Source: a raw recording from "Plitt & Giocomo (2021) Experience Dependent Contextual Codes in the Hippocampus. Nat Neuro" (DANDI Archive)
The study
Head-fixed mice run virtual linear tracks whose appearance is blended between two extremes (morph 0 and morph 1), during two-photon imaging of hippocampal CA1 through an implanted cannula. Rare morph mice train largely on the extremes; frequent morph mice see all morphs equally often. The study asks how prior experience shapes the way CA1 represents position and context.

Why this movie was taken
It is one excerpt of many sessions pairing imaging with behaviour, not chosen for its content. Awake female rare morph mouse R4 (CaMKII-cre); GCaMP6f in excitatory neurons of the pyramidal cell layer, brighter when calcium rises. Left: fluorescence. Right: same field, rise above each pixel's clip median divided by local noise; fine speckle is noise. 140 frames, 0 to 44.95 s, about 0.32 s each (5 raw frames averaged, then smoothed over neighbours, so fast events blur). Frames rigidly aligned; bleaching uncorrected; scale not recorded; view may be rotated or mirrored. Laps: 38 (morph 1) to 0.6 s; 39 (0.75) 2.8-14.9 s; 40 (0.25) 17.4-34.0 s; 41 (0) from 36.2 s. Rewards 11.5 and 27.9 s; licking 6.9-12.4, 27.2-29.3, 42.9-44.2 s; running nearly stops about 22-26 s.

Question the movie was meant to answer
Which cells, if any, brighten, when, and does their activity relate to position, track morph, running or reward?

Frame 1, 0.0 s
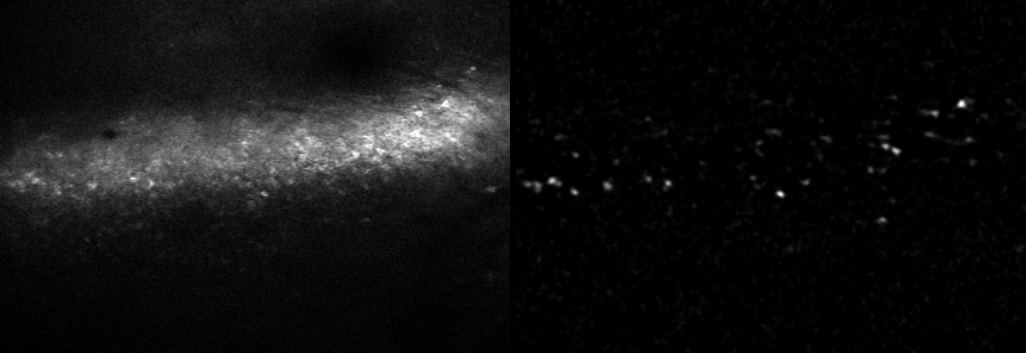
The field holds a strip of hippocampal CA1 in an awake mouse, where excitatory pyramidal neurons lie packed in a thin cell-body layer that the imaging plane cuts as a slanting band. The dimmer tissue on either side is probably neighbouring layers of dendrites and axons, and the dark gaps may be blood vessels. When a pyramidal cell fires, especially in a burst, calcium enters through voltage-gated channels and binds GCaMP6f, whose fluorescence rises quickly and fades over roughly a second. In other work, many CA1 cells fire as place cells, each within one stretch of track, and can switch fields or fall silent when the context changes. The coming laps step from near morph 1 to morph 0, testing whether this mouse, trained mostly on the extremes, recruits different cells.

At this moment, as lap 38 (morph 1) ends, a sparse, scattered set of about a dozen neurons has raised calcium. Compact, soma-like signals lie mainly along the band, the strongest near one end, with a close pair nearby, while most of the layer stays near baseline. Cells bright only in resting fluorescence may simply hold more indicator. The mouse is running fast near the end of the track, so these could be end-of-track cells, but one frame cannot show that.

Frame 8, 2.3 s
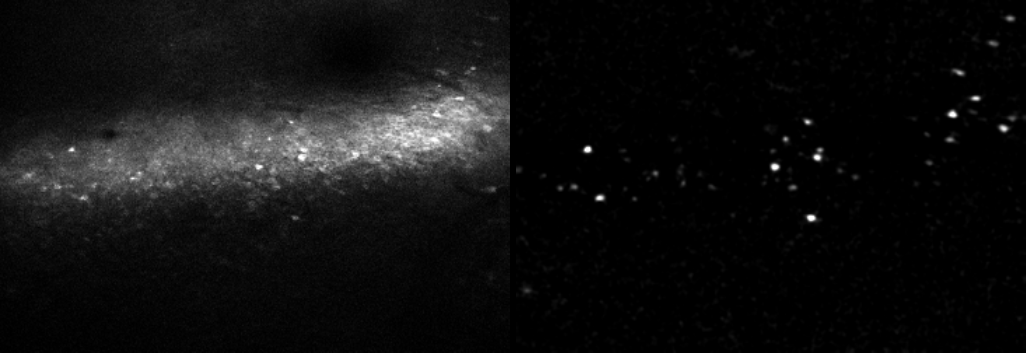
CA1 hands activity from one small group of pyramidal cells to another across the gap between laps. The cells active at the end of lap 38 fade to near baseline by about 1.3 s, at a pace that fits calcium clearance and GCaMP6f unbinding after firing stops. A few other cells peak and dim in between. From 1.3 to 2.3 s a new set rises: several compact somata near the middle of the band, including one at its edge, plus others toward both ends.

Bleaching cannot produce these rises. Because they develop at different times while nearby cells fade, staggered firing is likelier than whole-field brightening, though the streaked signals at one end could partly reflect tissue motion.

The first group's decline fits end-of-track tuning without proving it. The new group rises before lap 39 begins, so morph 0.75 probably did not trigger it; it may follow the gap itself, running or elapsed time. Repeated gaps can test this.

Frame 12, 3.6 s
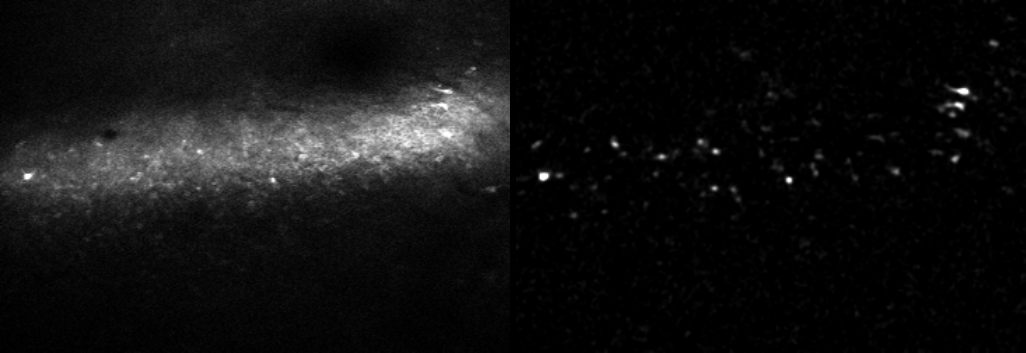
CA1 hands activity over again as the mouse enters lap 39 (morph 0.75). The group that rose in the gap, including the mid-band pair and the cell at the layer's edge, holds through 2.6 s and is mostly near baseline by 3.6 s. Meanwhile a cell near one end of the band and a cluster near the other climb from faint at 2.9 s to strong at 3.6 s, joined by a smaller mid-band cell. One outlying cell peaks between the two groups, so the turnover is staggered.

Two of the newly active cells carry tapering tails, probably calcium in proximal dendrites lying in the imaging plane. A fading round neighbour stays compact and in place, which weakens the earlier suggestion of tissue motion.

The new rises begin around lap onset, fitting start-of-track place cells, but smoothing blurs the exact order. Whether they respond to position or to morph 0.75 depends on whether they return at the starts of laps 40 and 41.

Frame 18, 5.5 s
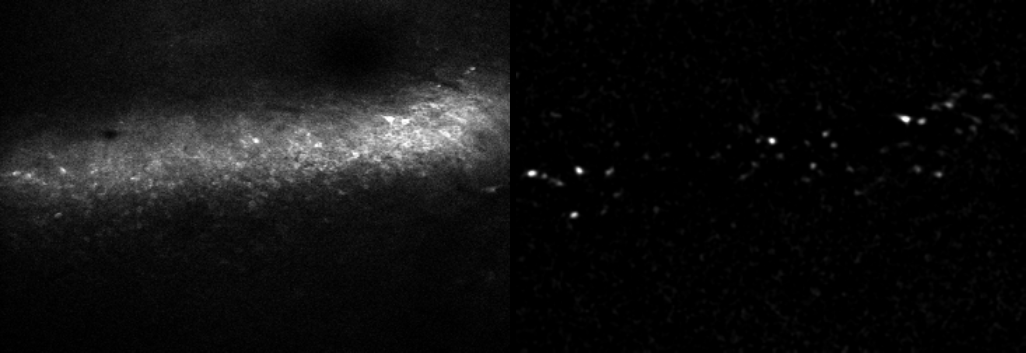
CA1 relays activity through at least two more small groups of pyramidal cells as lap 39 proceeds. The lap-onset cells decline unevenly: the strong one near one end of the band is dim by about 4.9 s, and most of the opposite cluster fades by 5.5 s. Meanwhile a mid-band cell climbs from 3.9 s, holds to about 4.9 s and then falls, while a cell outside the main band holds a steady plateau from about 4.2 to 5.2 s and is clearly weakening by 5.5 s. As the mid-band cell wanes, a neighbouring pair, one with a dendrite-like taper, rises from about 4.5 s, along with another mid-band cell and two near the far end.

Successive groups are scattered and overlapping, so this is not a wave sweeping along the layer. That fits place cells with staggered fields, which in other work show no relation between firing position and anatomical neighbourhood (PMC12933062). The plateaus probably reflect continued firing. All these rises precede licking and reward, so neither triggered them, but position and elapsed time remain confounded within one lap.

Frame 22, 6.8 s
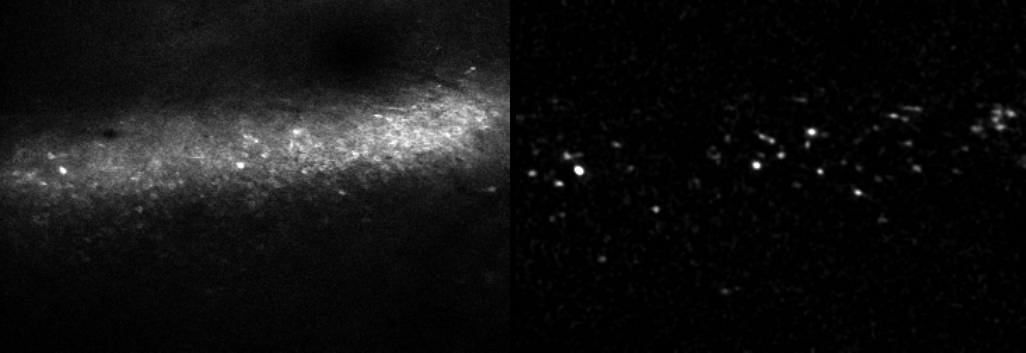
CA1 keeps passing activity between small sets of pyramidal cells as the mouse moves deeper into lap 39. The cell outside the main band, active since about 4.2 s, loses most of its signal by 5.8 s. The dendrite-tapered cell fades more slowly, after its partner. The two cells near the far end now diverge: one strengthens through 6.1 s and stays strong, while the other wanes, so neighbours do not share one firing schedule.

Another cell climbs at 5.8 s, peaks near 6.1 s and is dim by 6.8 s, fitting a short burst followed by calcium clearance. A cell at the layer's edge rises alongside it but persists, probably because it keeps firing. Two mid-band somata strengthen last, by 6.8 s, as a cluster builds at the opposite end; its streaks could be dendrites or slight motion.

These late rises begin just before licking starts at 6.9 s. They could mark position, approach to an expected reward site or lick preparation, but not reward delivery.

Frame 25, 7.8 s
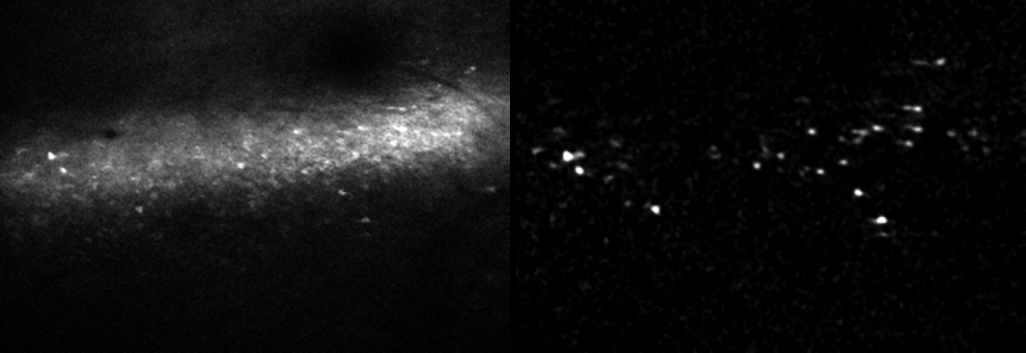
CA1 recruits another scattered set of pyramidal cells as licking begins, while the previous set wanes. The two mid-band somata that rose last fade unevenly through 7.8 s. Near one end of the band, a cell beside a long-active neighbour climbs steadily and overtakes it as the neighbour dims. Two cells off the band's edge also build: one on that same side, and one farther along that is faint at 6.8 s and among the strongest by 7.4 s. Their compact shape and sustained rise fit continued firing.

At the opposite end, the cluster fades by 7.4 s while several tailed signals emerge, their tails roughly parallel. These could be somata with aligned proximal dendrites, but a thin dark line, probably a vessel, sharpens nearby from 7.1 s, so a small focus shift may contribute, which revives the motion caveat there.

The compact cells were already faintly active at 6.8 s, just before licking, and reward is still over 3 s away. Approach, position or lick preparation therefore fits better than reward delivery.

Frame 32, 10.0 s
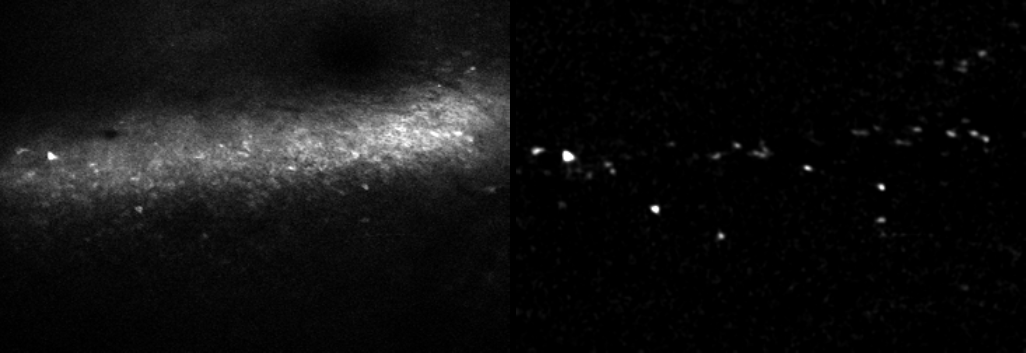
CA1 now combines a sustained core of active pyramidal cells with continued turnover around it, as the mouse slows and licks in lap 39 before reward. The cell that overtook its neighbour near one end of the band stays strong to 10.0 s, as does the off-edge cell on that side, while the neighbour is nearly dark by 8.4 s. Such persistence outlasts GCaMP6f decay, so these cells probably keep firing. The opposite off-edge cell dips at 8.4 s, recovers and weakens by 10.0 s, fitting repeated bursts.

Elsewhere, adjacent cells swap: one mid-band soma rises by 8.4 s and holds as its partner fades, and another off-edge cell strengthens as one nearby declines. Three cells at the far end brighten by 8.4 s and persist, while the tailed signals there mostly wane, where small focus shifts remain possible. A separate outlying cell appears at 9.7 s.

Running has dropped from about 41 cm/s in the previous two seconds to 17 cm/s, so the mouse covers only about 30 cm here. Slower travel through place fields is therefore the simplest reason for the longer activity, although pre-reward tuning or licking-related firing could add to it. Reward is still 1.5 s away.

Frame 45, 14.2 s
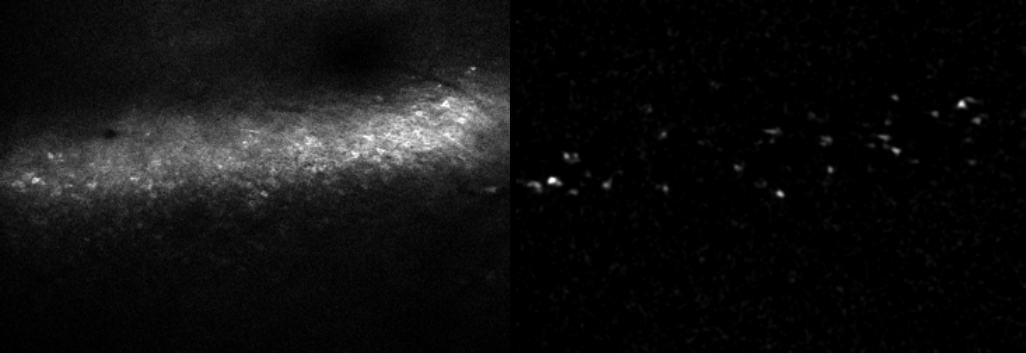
CA1 carries a few pre-reward cells through reward, then brings back the ensemble that had marked the end of the previous lap. The strongest cell near one end of the band stays bright through 12.9 s, fades at 13.6 s and is dim by 14.2 s. An off-edge cell toward the opposite end also holds through 12.9 s, then drops to near baseline by 13.6 s. The first side's off-edge cell is already much weaker by 10.7 s, so these neurons do not share one reward-locked response. The population is sparse at 12.3 s, with no broad activation after reward at 11.5 s. The two persistent cells outlast licking by at least half a second, so calcium decay could explain much of that tail, and a reward-zone or licking link remains open.

From 12.9 s, new cells appear at both ends, some only briefly. By 14.2 s, near the end of the track, the soma, the close pair and many weaker cells that were active as lap 38 ended light up again at the same sites, and the whole pattern matches (correlation 0.73 with 0.0 s). The same cells firing at the same stretch of track on two laps is strong evidence for position-linked firing, and morph 0.75 here reuses the end-of-track cells of morph 1.

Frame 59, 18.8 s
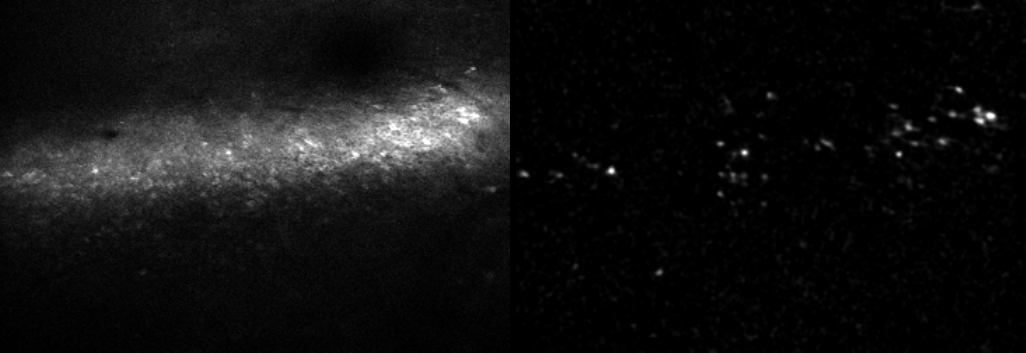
CA1 replays the handover of the previous gap almost cell for cell, then departs from it as lap 40 (morph 0.25) begins. The end-of-track ensemble peaks at about 14.6 s, sharing 10 of 13 active sites with the end of lap 38, and is nearly dark by 15.8 s. The next cells also follow in the earlier order: a cell with a dendrite-like taper peaks at 15.8 s, as it did about 1.3 s into the clip. Such repetition in order and timing after each lap end fits a sequence tied to distance or time past the track end.

The match then fades. A mid-band pair and a nearby compact soma hold to 17.1 s and drop by 18.1 s, but only one of the pair belongs to the earlier gap's pair, and by about 16.2 s the overall pattern has largely diverged.

After onset at 17.4 s, a compact cell and an off-edge cell peak by 18.1 s; the first, also active late in the earlier gap, is dim by 18.8 s as its neighbours form a strong cluster. This cluster and the soma active at the opposite end are not the cells that marked lap 39's onset; at the two lap onsets, no more sites are shared than chance predicts. That fits a change of cell set between morphs 0.75 and 0.25, although one lap of each cannot prove it. No licking or reward occurs here.

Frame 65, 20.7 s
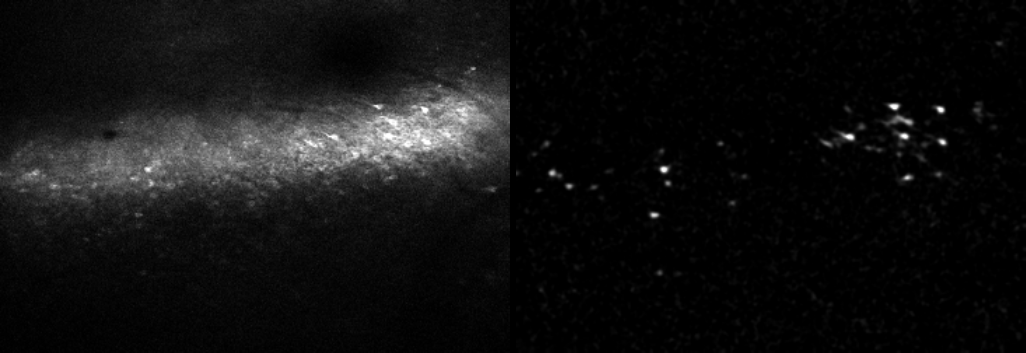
CA1 moves from its lap-onset group to a larger, staggered set as the mouse advances through lap 40 (morph 0.25). The onset cluster fades from 19.1 s and is faint by 20.0 s, while the soma active at the opposite end is lost by about 19.7 s. Near the cluster, a winged cell at the layer's edge rises by 19.4 s and stays strong to 20.7 s, too long for a single brief transient, so it probably keeps firing. A tailed neighbour peaks around 19.4–19.7 s and then weakens, as two more tailed cells take over from 20.0 s. A mid-band group also dims as a pair toward the opposite end and an off-edge cell rise from 20.4 s.

The roughly parallel tails fit calcium in aligned proximal dendrites. Vessel-like dark lines look sharper too, as when tailed signals appeared in lap 39, so a focus shift may expose some of them. It cannot easily explain neighbours rising and falling at different times. Position-linked firing remains likely, and licking and reward are absent.

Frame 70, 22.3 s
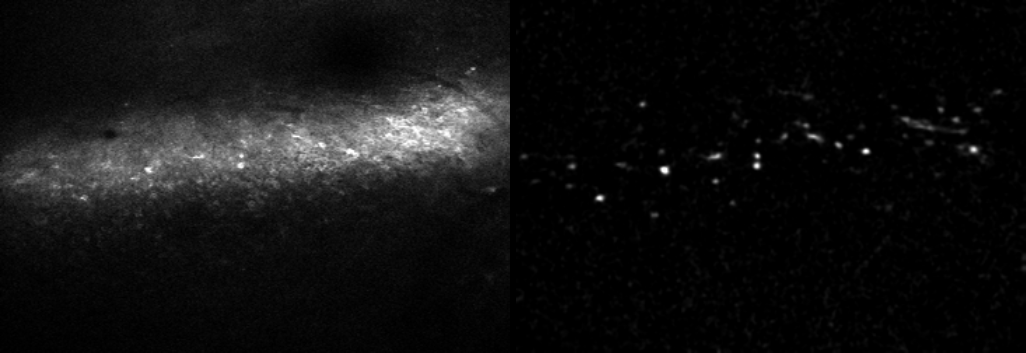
CA1 hands activity to a new scattered set of pyramidal cells as the mouse slows toward its pause in lap 40. The tailed cells near one end of the band fade from 21.0 s and are mostly faint by 21.7 s, while the winged edge cell lasts until about 22.0 s. Their unequal decay fits cells that stopped firing at different times.

A mid-band soma appears abruptly at 21.3 s, peaks by 21.7–22.0 s and then weakens as its immediate neighbour rises. Toward the opposite end, a lower-edge cell climbs on a similar schedule, and a soma active at 20.7 s dips and then recovers by 22.3 s, probably through renewed firing. Another compact cell becomes strong at 22.0 s.

Most of these rises begin before running nearly stops, so they could mark position or deceleration. The long, thin signals near the fading cluster from 22.0 s may be dendrites, or tissue shifting as the mouse stops. Whether the compact cells stay active through the pause could help separate position from movement.

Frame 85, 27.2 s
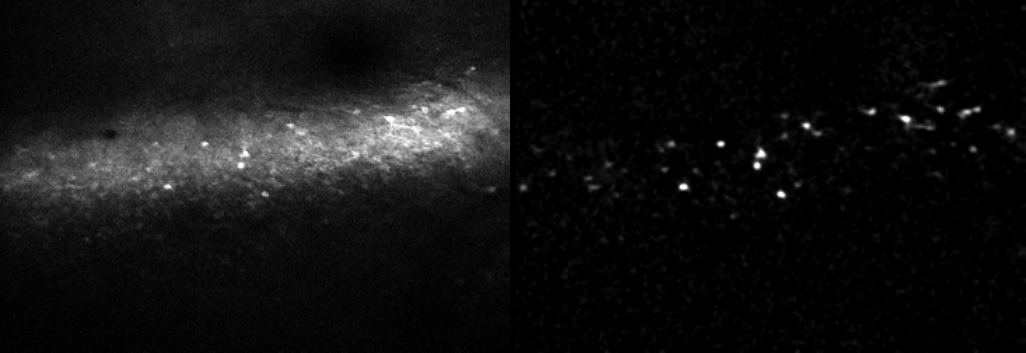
CA1 falls nearly quiet while the mouse pauses, then re-engages as running resumes. Most cells active at 22.3 s fade by 23.9 s. A few others fire during the pause itself: one toward an end of the band is bright at 23.6–24.6 s, another lies between it and mid-band at about 23.3–25 s, and a mid-band soma climbs from faint at 23.9 s, holds through 26.5 s and weakens by 27.2 s. By 25.5 s it is the only strong cell, so some firing continues without locomotion. In other work, CA1 place cells can keep signalling location during immobility (PMC13400744).

By 26.5 s the population returns. About half of the cells active just before the pause reactivate at the same sites, including the lower one of the earlier mid-band pair and another nearby, which then diverge: the first strengthens as the second dims. Because the mouse has advanced only about 20–30 cm, this favours place firing gated by running. In other work, stopping weakens theta and place-cell firing. New edge cells and tailed cells join by 27.2 s, as licking starts but before reward. The streaks also wane and return with movement, so tissue motion remains possible for them.

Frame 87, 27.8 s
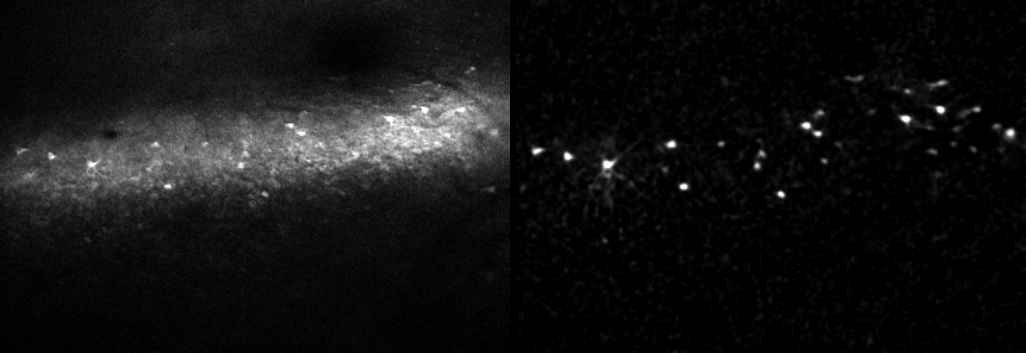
CA1 recruits a new group of pyramidal cells just before reward, and one fires strongly enough to reveal its dendrites. At the end of the band that was nearly quiet at 27.2 s, three somata rise by 27.5 s and strengthen by 27.8 s. One sends out fine processes on several sides, which brighten with its soma and stay in place. This is probably a burst whose back-propagating spikes, perhaps with a dendritic plateau, open calcium channels along the arbor. In other work, CA1 plateaus can create or reshape place fields, but a plateau cannot be confirmed here. Tissue motion is a poor explanation for an arbor converging on one soma.

Another of the three is the same cell that dominated the layer before reward in lap 39. It switches on near 235 cm and around lick onset in both laps, although the rewards came at different places (360 and 241 cm). Position, reward expectation and licking all remain possible for it; in other work, some CA1 cells hold their fields relative to reward rather than to the track (PMC12229899).

Turnover continues elsewhere: the mid-band pair and a nearby compact cell fade, another soma rises beside them, and two edge cells persist. The new rises begin before reward at 27.9 s, so approach, position or licking fits better than reward delivery, though temporal smoothing blurs exact onset.

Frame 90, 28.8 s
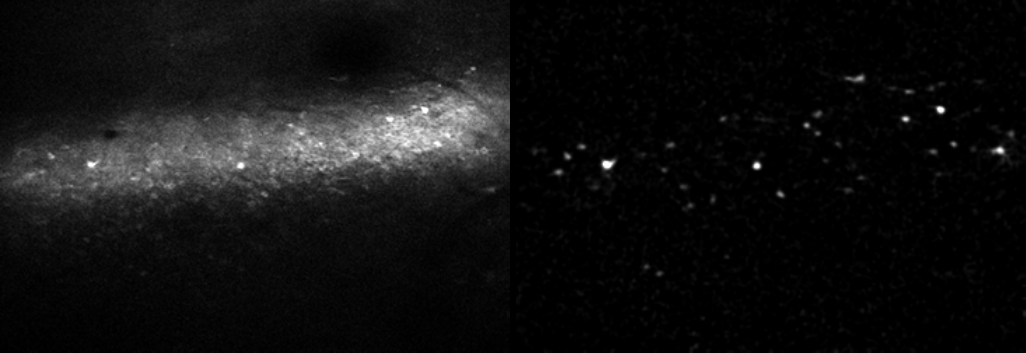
CA1 stays sparse through reward: most pre-reward cells fall silent while a few persist or re-fire. The cell that lit up its arbor keeps a strong soma to 28.8 s, but its fine processes dim from 28.1 s and are nearly lost by the end. A strong burst probably ended while the soma kept firing or cleared its larger calcium load slowly, since thin processes generally clear calcium faster. The weaker dendritic signal would also sink into noise sooner, so a plateau remains unproven.

Its neighbours decay at different rates, and of the two persistent edge cells toward the opposite end, one holds better than the other. A mid-band soma climbs from 28.1 s to become one of the strongest by 28.8 s, but it is not newly recruited by reward: it is the lower cell of the mid-band pair, active before the pause and again as running resumed, and it had only dipped to about half strength at 28.1 s. A cell at the far end appears with short processes as its neighbour fades.

The far-end cell is thus the clearer newcomer after reward at 27.9 s, though licking and position change too. As in lap 39, reward brings no broad activation; the overall signal peaks just before delivery and then falls.

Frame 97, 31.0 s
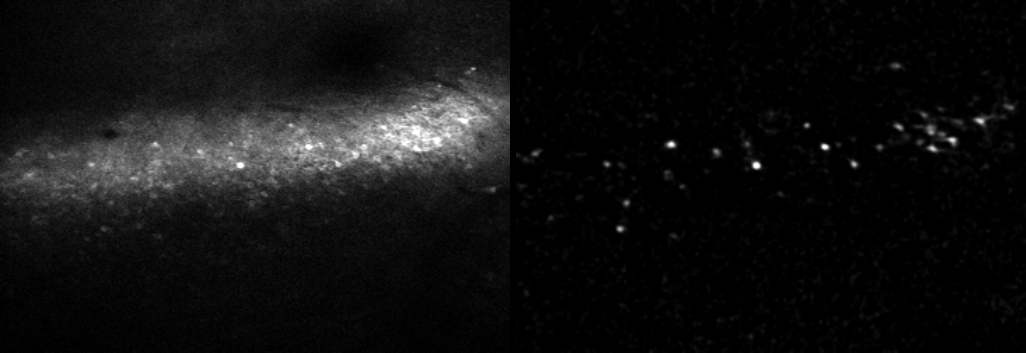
CA1 keeps part of its pre-reward set in play while the mouse lingers past reward, then recruits new cells as it speeds up. The cell that lit up its arbor declines slowly and is faint by 31.0 s, while a neighbour rises at 29.1–29.4 s and is lost by 30.4 s, consistent with a short burst. The far-end cell with short processes holds to 29.8 s, then drops sharply. The mid-band soma that had dipped at reward stays strong to 31.0 s, long past licking's end at 29.3 s, so licking alone is unlikely to sustain it.

Several cells that had fired just before or around reward fire again: two mid-band somata around 29.8–30.4 s and another after 30.4 s. The mouse covers only about 17 cm between 28 and 30 s, so it may still be within or near their fields; their return also argues against a response to reward delivery itself. Other cells are new, first one outside the band and then one mid-band.

From 30.4 s, as running picks up, a cluster builds near one end, its cells strengthening unequally. These rises come more than 2 s after reward, favouring position-linked firing. Vessel-like lines sharpen beside the cluster, so a small focus shift could contribute there, but hardly explains the isolated, staggered somata elsewhere.

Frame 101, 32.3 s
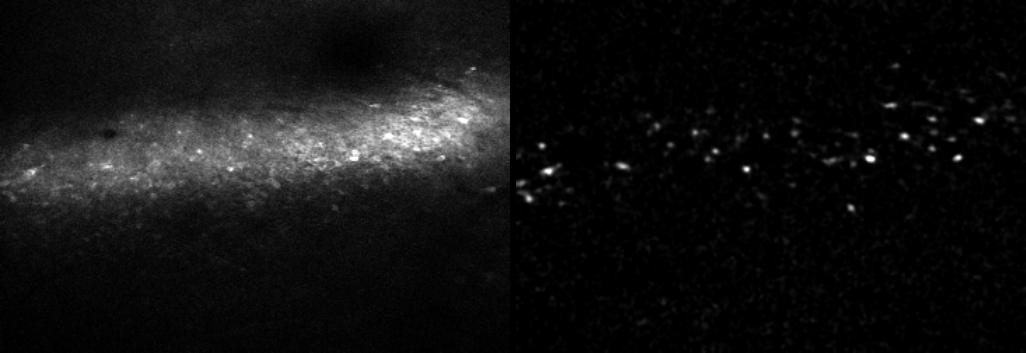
CA1 hands activity from its post-reward cells to a late-lap set as the mouse nears the end of lap 40 (morph 0.25). The mid-band soma that held through the reward period dims by 31.4 s and is lost by 31.7 s, as an adjacent soma takes over and holds to 32.3 s. Farther along, one soma peaks at 31.4–31.7 s and fades while its neighbour climbs to become one of the strongest.

The cluster sorts itself unevenly: two somata fade, another peaks at 31.7–32.0 s, and a new one rises beside them. A persistent edge cell loses its tapering process before its soma, fitting faster calcium clearance from thin dendrites. These opposing changes at fixed sites make a focus shift an unlikely main cause.

Cells at the opposite end also strengthen from 31.7 s. Lap 39 likewise recruited both ends late on, but with other cells: none of the sites active at 12.9–13.9 s is active here. The resemblance in layout therefore says nothing about shared tuning. Running on past reward and licking still favours position-linked firing, now by a different set of cells than in morph 0.75.

